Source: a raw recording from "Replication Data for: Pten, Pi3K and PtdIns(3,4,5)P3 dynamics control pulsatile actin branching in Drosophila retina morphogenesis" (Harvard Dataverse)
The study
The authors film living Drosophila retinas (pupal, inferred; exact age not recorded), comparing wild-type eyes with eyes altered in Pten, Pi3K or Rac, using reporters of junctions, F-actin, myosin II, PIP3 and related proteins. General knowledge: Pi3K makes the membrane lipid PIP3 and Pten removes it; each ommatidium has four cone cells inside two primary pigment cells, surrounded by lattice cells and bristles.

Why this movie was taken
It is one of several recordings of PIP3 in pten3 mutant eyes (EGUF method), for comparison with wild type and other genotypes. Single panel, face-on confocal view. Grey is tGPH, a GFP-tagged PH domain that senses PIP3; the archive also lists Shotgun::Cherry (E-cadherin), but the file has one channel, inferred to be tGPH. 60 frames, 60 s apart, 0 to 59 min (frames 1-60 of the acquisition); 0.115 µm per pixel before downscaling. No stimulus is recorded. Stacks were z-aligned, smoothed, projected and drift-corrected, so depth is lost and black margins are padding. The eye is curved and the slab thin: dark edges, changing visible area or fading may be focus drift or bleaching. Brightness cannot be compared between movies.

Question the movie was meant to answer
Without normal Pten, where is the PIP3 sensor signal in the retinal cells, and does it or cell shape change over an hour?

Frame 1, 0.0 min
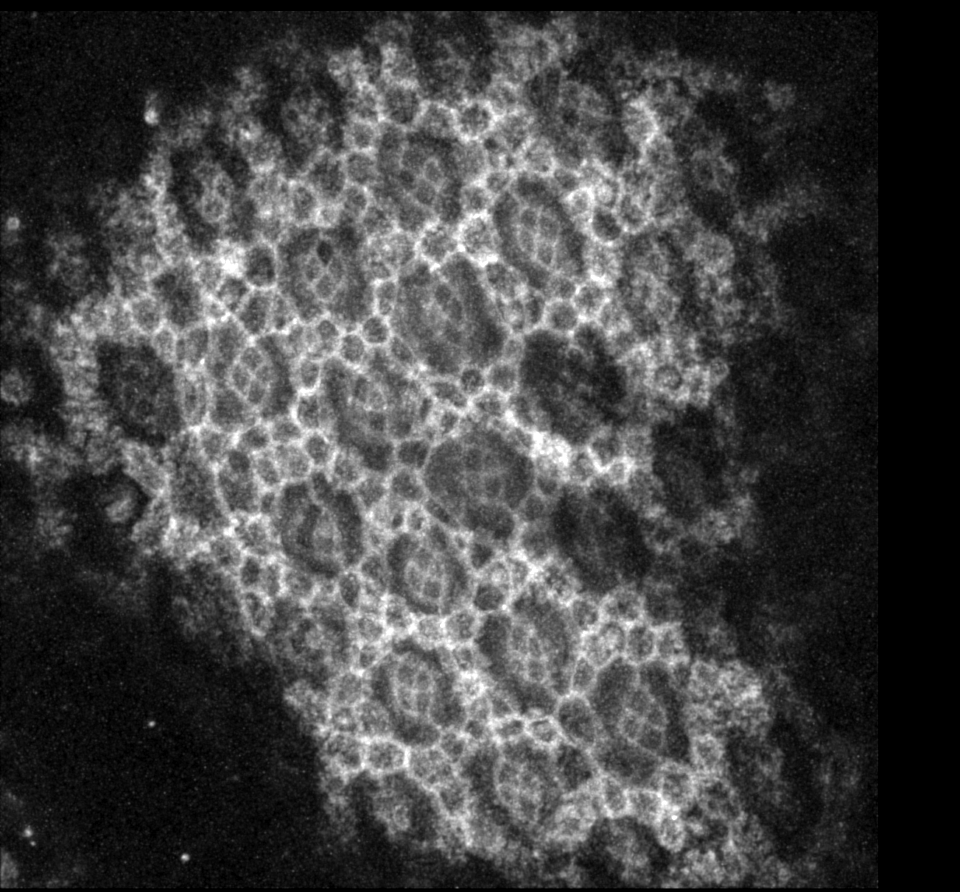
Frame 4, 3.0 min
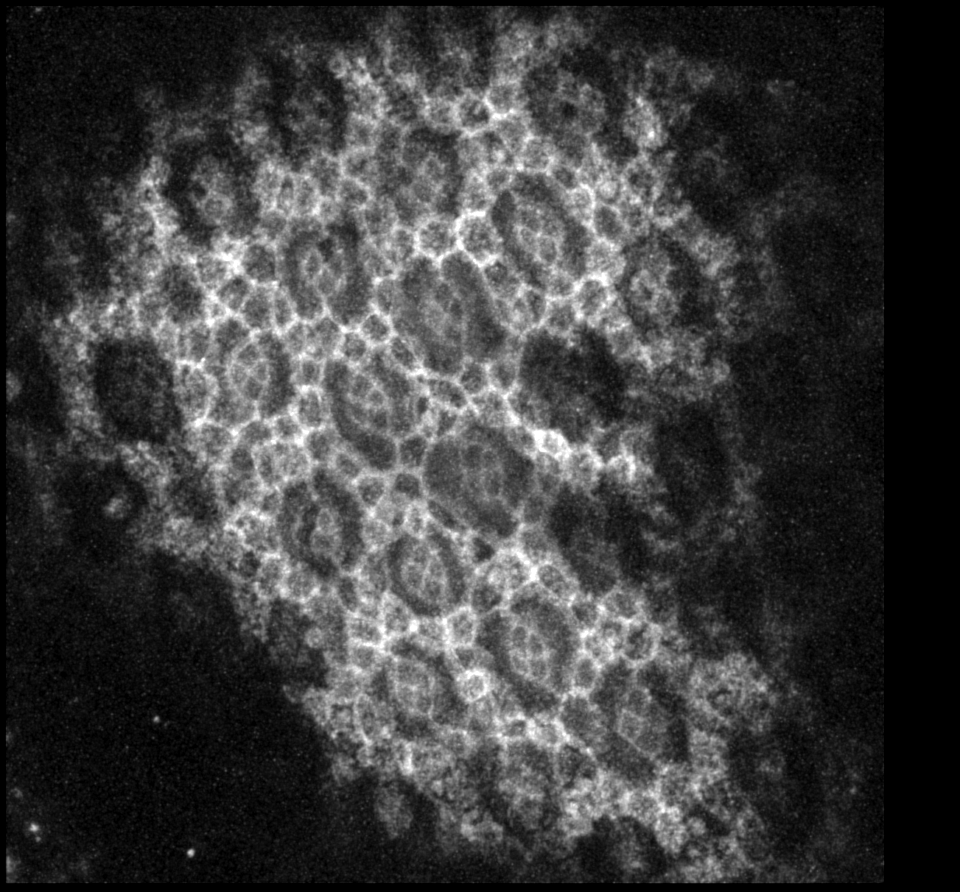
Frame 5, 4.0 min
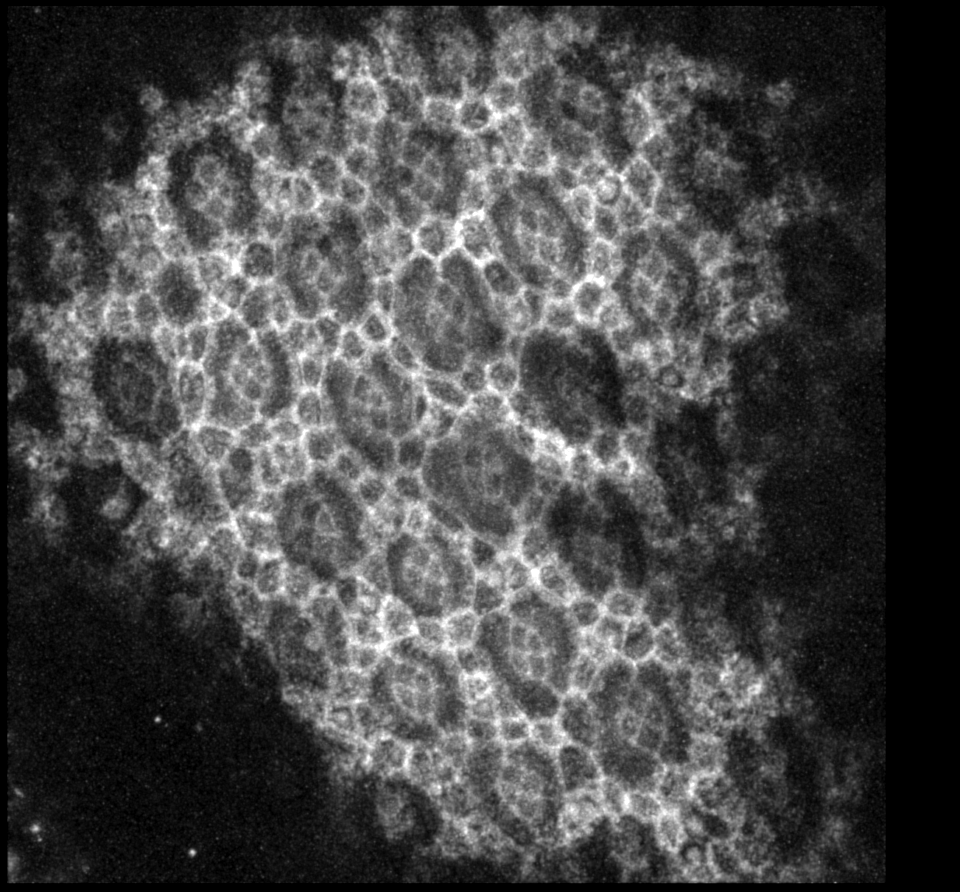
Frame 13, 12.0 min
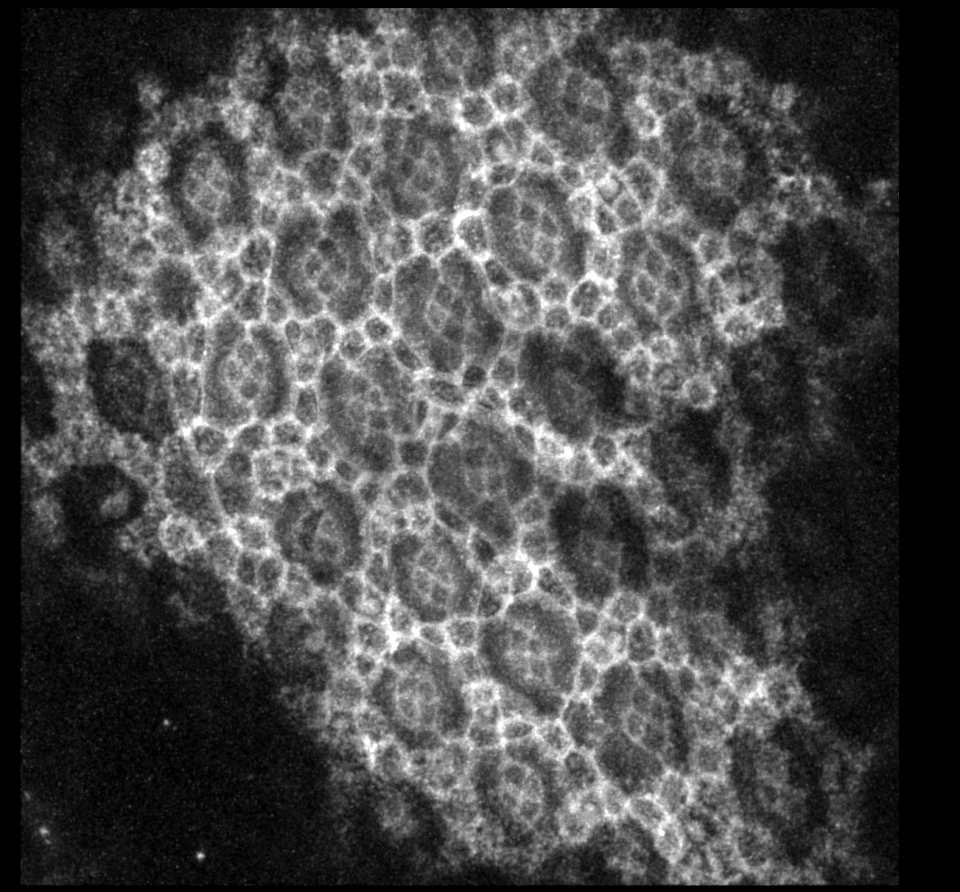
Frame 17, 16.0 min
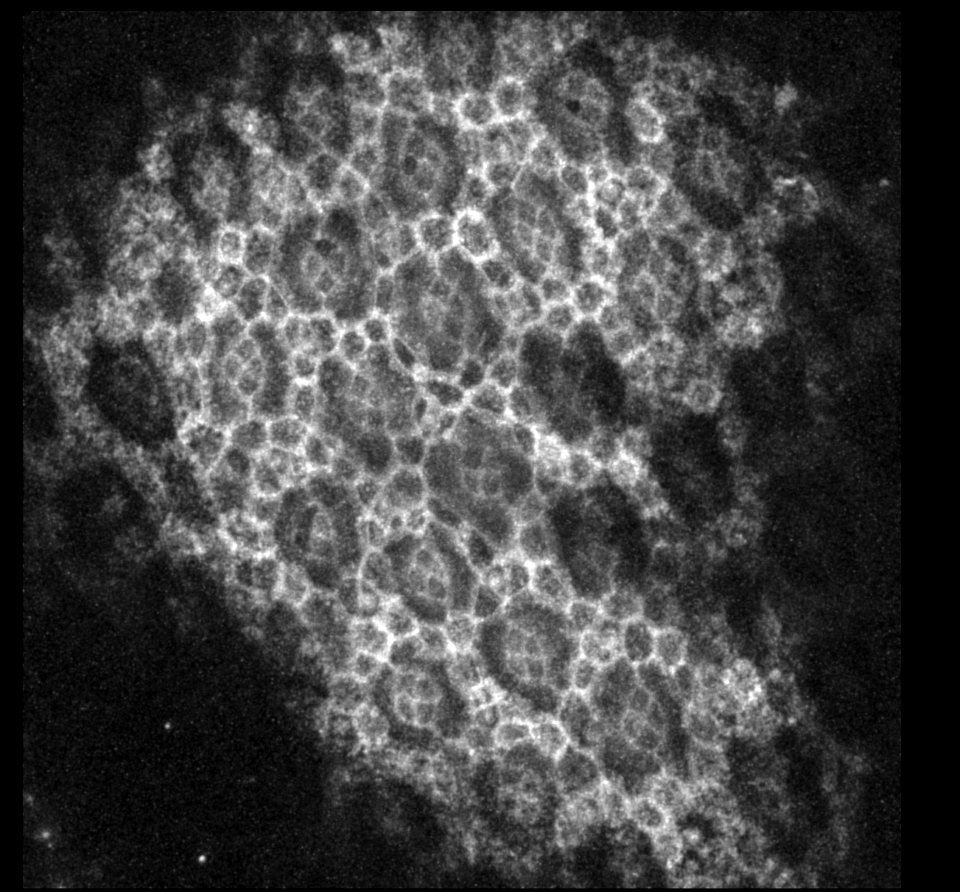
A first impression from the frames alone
Sensor is stronger over cone cells than primary cells, the reverse of the wild-type pattern noted earlier. Seen: central cone-cell clusters outshine primary-cell interiors throughout. The earlier comparison found the opposite order in two wild-type recordings and the same order in a second mutant eye. Established: Pten removes PIP3. Inference: cone cells may normally depend on Pten more than primary cells do. This within-movie ratio avoids absolute brightness, but age, depth and membrane folding could also reverse it.

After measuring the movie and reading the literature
Losing Pten reverses the eye's lipid-sensor pattern
In all 59 measured eye units from three fly eyes lacking normal Pten, a sensor for the lipid PIP3 was brighter over the central cone cells than over the surrounding primary cells, the reverse of all 65 units from three other eyes; the cause is untested.

What could not be tested comes first: there is no PIP3-blind membrane marker, no depth stack, no age and no Pi3K test in these files. Pi3K-CAAX could not be opened. The pattern is established; its cause is not.

Each ommatidium has four cone cells inside two broad primary pigment cells, with small lattice cells outside. tGPH senses PIP3, which Pten removes. The first reader said that cones outshine primary cells in pten eyes, the reverse of wild type.

That holds in 59 of 59 ommatidia from three pten eyes (medians 1.44, 1.45, 1.68) and 0 of 65 from two wild-type eyes and one Rac1 Rac2 eye (0.87, 0.81, 0.73). It lasts the hour. Exceptions are few: 3 of 759 single pten measurements are not above 1, and 14 of 362 wild-type ones are above 1. The Rac eye, made by the same EGUF method, keeps the wild-type order.

The inference that cones are special is weaker. Lattice interiors also rise against primary interiors, from about 1.05 to 1.3-1.95, though ranges overlap. Primary cells fall to about half of the lattice border signal. The simplest account (inference, about 50%) is sensor leaving the cytosol for membranes, which favours small cells. Greater Pten dependence in cone and lattice cells remains possible (27%).

The balance of contacts changes too. The cone-primary rim, located separately in each sector, outshines cone contacts in 63 of 64 non-pten ommatidia and 0 of 57 pten ones. The rim is not lost: it still exceeds primary interior in 57 of 57.

Depth contributes. The pten ratio grows towards the field edge (rho 0.55-0.66), and in this movie extrapolates to only 1.07 at the centre. Central-third ommatidia still do not overlap: at least 1.16 in pten, at most 0.97 elsewhere. Projection can mix membrane with cytosol, and slab depths are unmatched, so part of the effect may be optical. E-cadherin leaking into the grey channel fits poorly.

The nearest paper opened, PMC5443664, shows that the cone-primary interface is distinct for myosin, without PIP3 or Pten in the passages read. The source, Dev. Cell 2024, was identified but not readable, so absence from print is not shown. A membrane marker beside tGPH in age-matched pten mosaics, with full stacks, would decide.

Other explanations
1. Cone and lattice cells depend on Pten more than primary cells (about 27%). For: no overlap in cone/primary; changed balance of rim and cone contacts. Against: not cone-specific; lattice ranges overlap; no Pten, Pi3K or membrane readout.
2. Depth or tissue shape (about 15%). For: the pten ratio depends on position (rho 0.55-0.66), with a centre intercept as low as 1.07; in pten movie 2 dimmer ommatidia have higher ratios (rho -0.63). Against: central-third ommatidia do not overlap (1.16 or more against 0.97 or less); in wild type E-cadherin is strong over cones (2.4-2.6), so their apices are in the slab. Depths outside the slab are untested.
3. Age (about 5%): not recorded, so not testable; the three non-pten eyes share one order.
4. E-cadherin leak into the grey file (about 3%): a 30% green mix matches cone/primary (1.37-1.41) but gives lattice/primary 1.12-1.19 and more punctate cones (1.93-1.98 against 1.50-1.67). Against this rejection: pure WT 4 E-cadherin has lattice/primary 1.59, inside the pten range, and pten lacks a second channel to check directly.
5. EGUF method: the EGUF Rac eye keeps the wild-type order (37 of 37), but on another chromosome arm.

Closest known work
Nearest opened: PMC5443664 (Chan 2017, passages). Same: pupal ommatidia, and the cone-primary interface differs from cone-cone contacts (myosin II 2.2-fold higher). Differs: no PIP3 or Pten in the passages returned. Left as new relative to it: the tGPH order in wild type and its reversal in pten.
PMC12848579 (passages): apical actin in primary cells; no Pten or PIP3 result in the passages read.
Not opened: the source paper; PMC10737437 and PMC5856465 were not available.

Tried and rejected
E-cadherin leak (mixing). Fixed-annulus error in the rim measure: an adaptive rim gives the same order but shows the rim is not lost, so my first wording is narrowed. Gamma cannot change order. Smaller ROIs keep order.
Could projection or processing produce it? Yes in part: z-projection mixes apical membrane, blurred borders and cytosol, and could raise small cells over broad ones; slab position is unmatched, and the Rac file is a maximum of two depths. It would have to act differently by genotype. My averaged pictures are illustrative; counts come from single frames. Deposited excerpts (frames 1-60, 10-69) are unlikely to matter, as the order holds throughout.
Limits: ommatidia were chosen by eye on the sensor image, leaving out most dark edge units; eyes are the replicates (3 against 2 plus 1), so no p value for genotype is claimed.

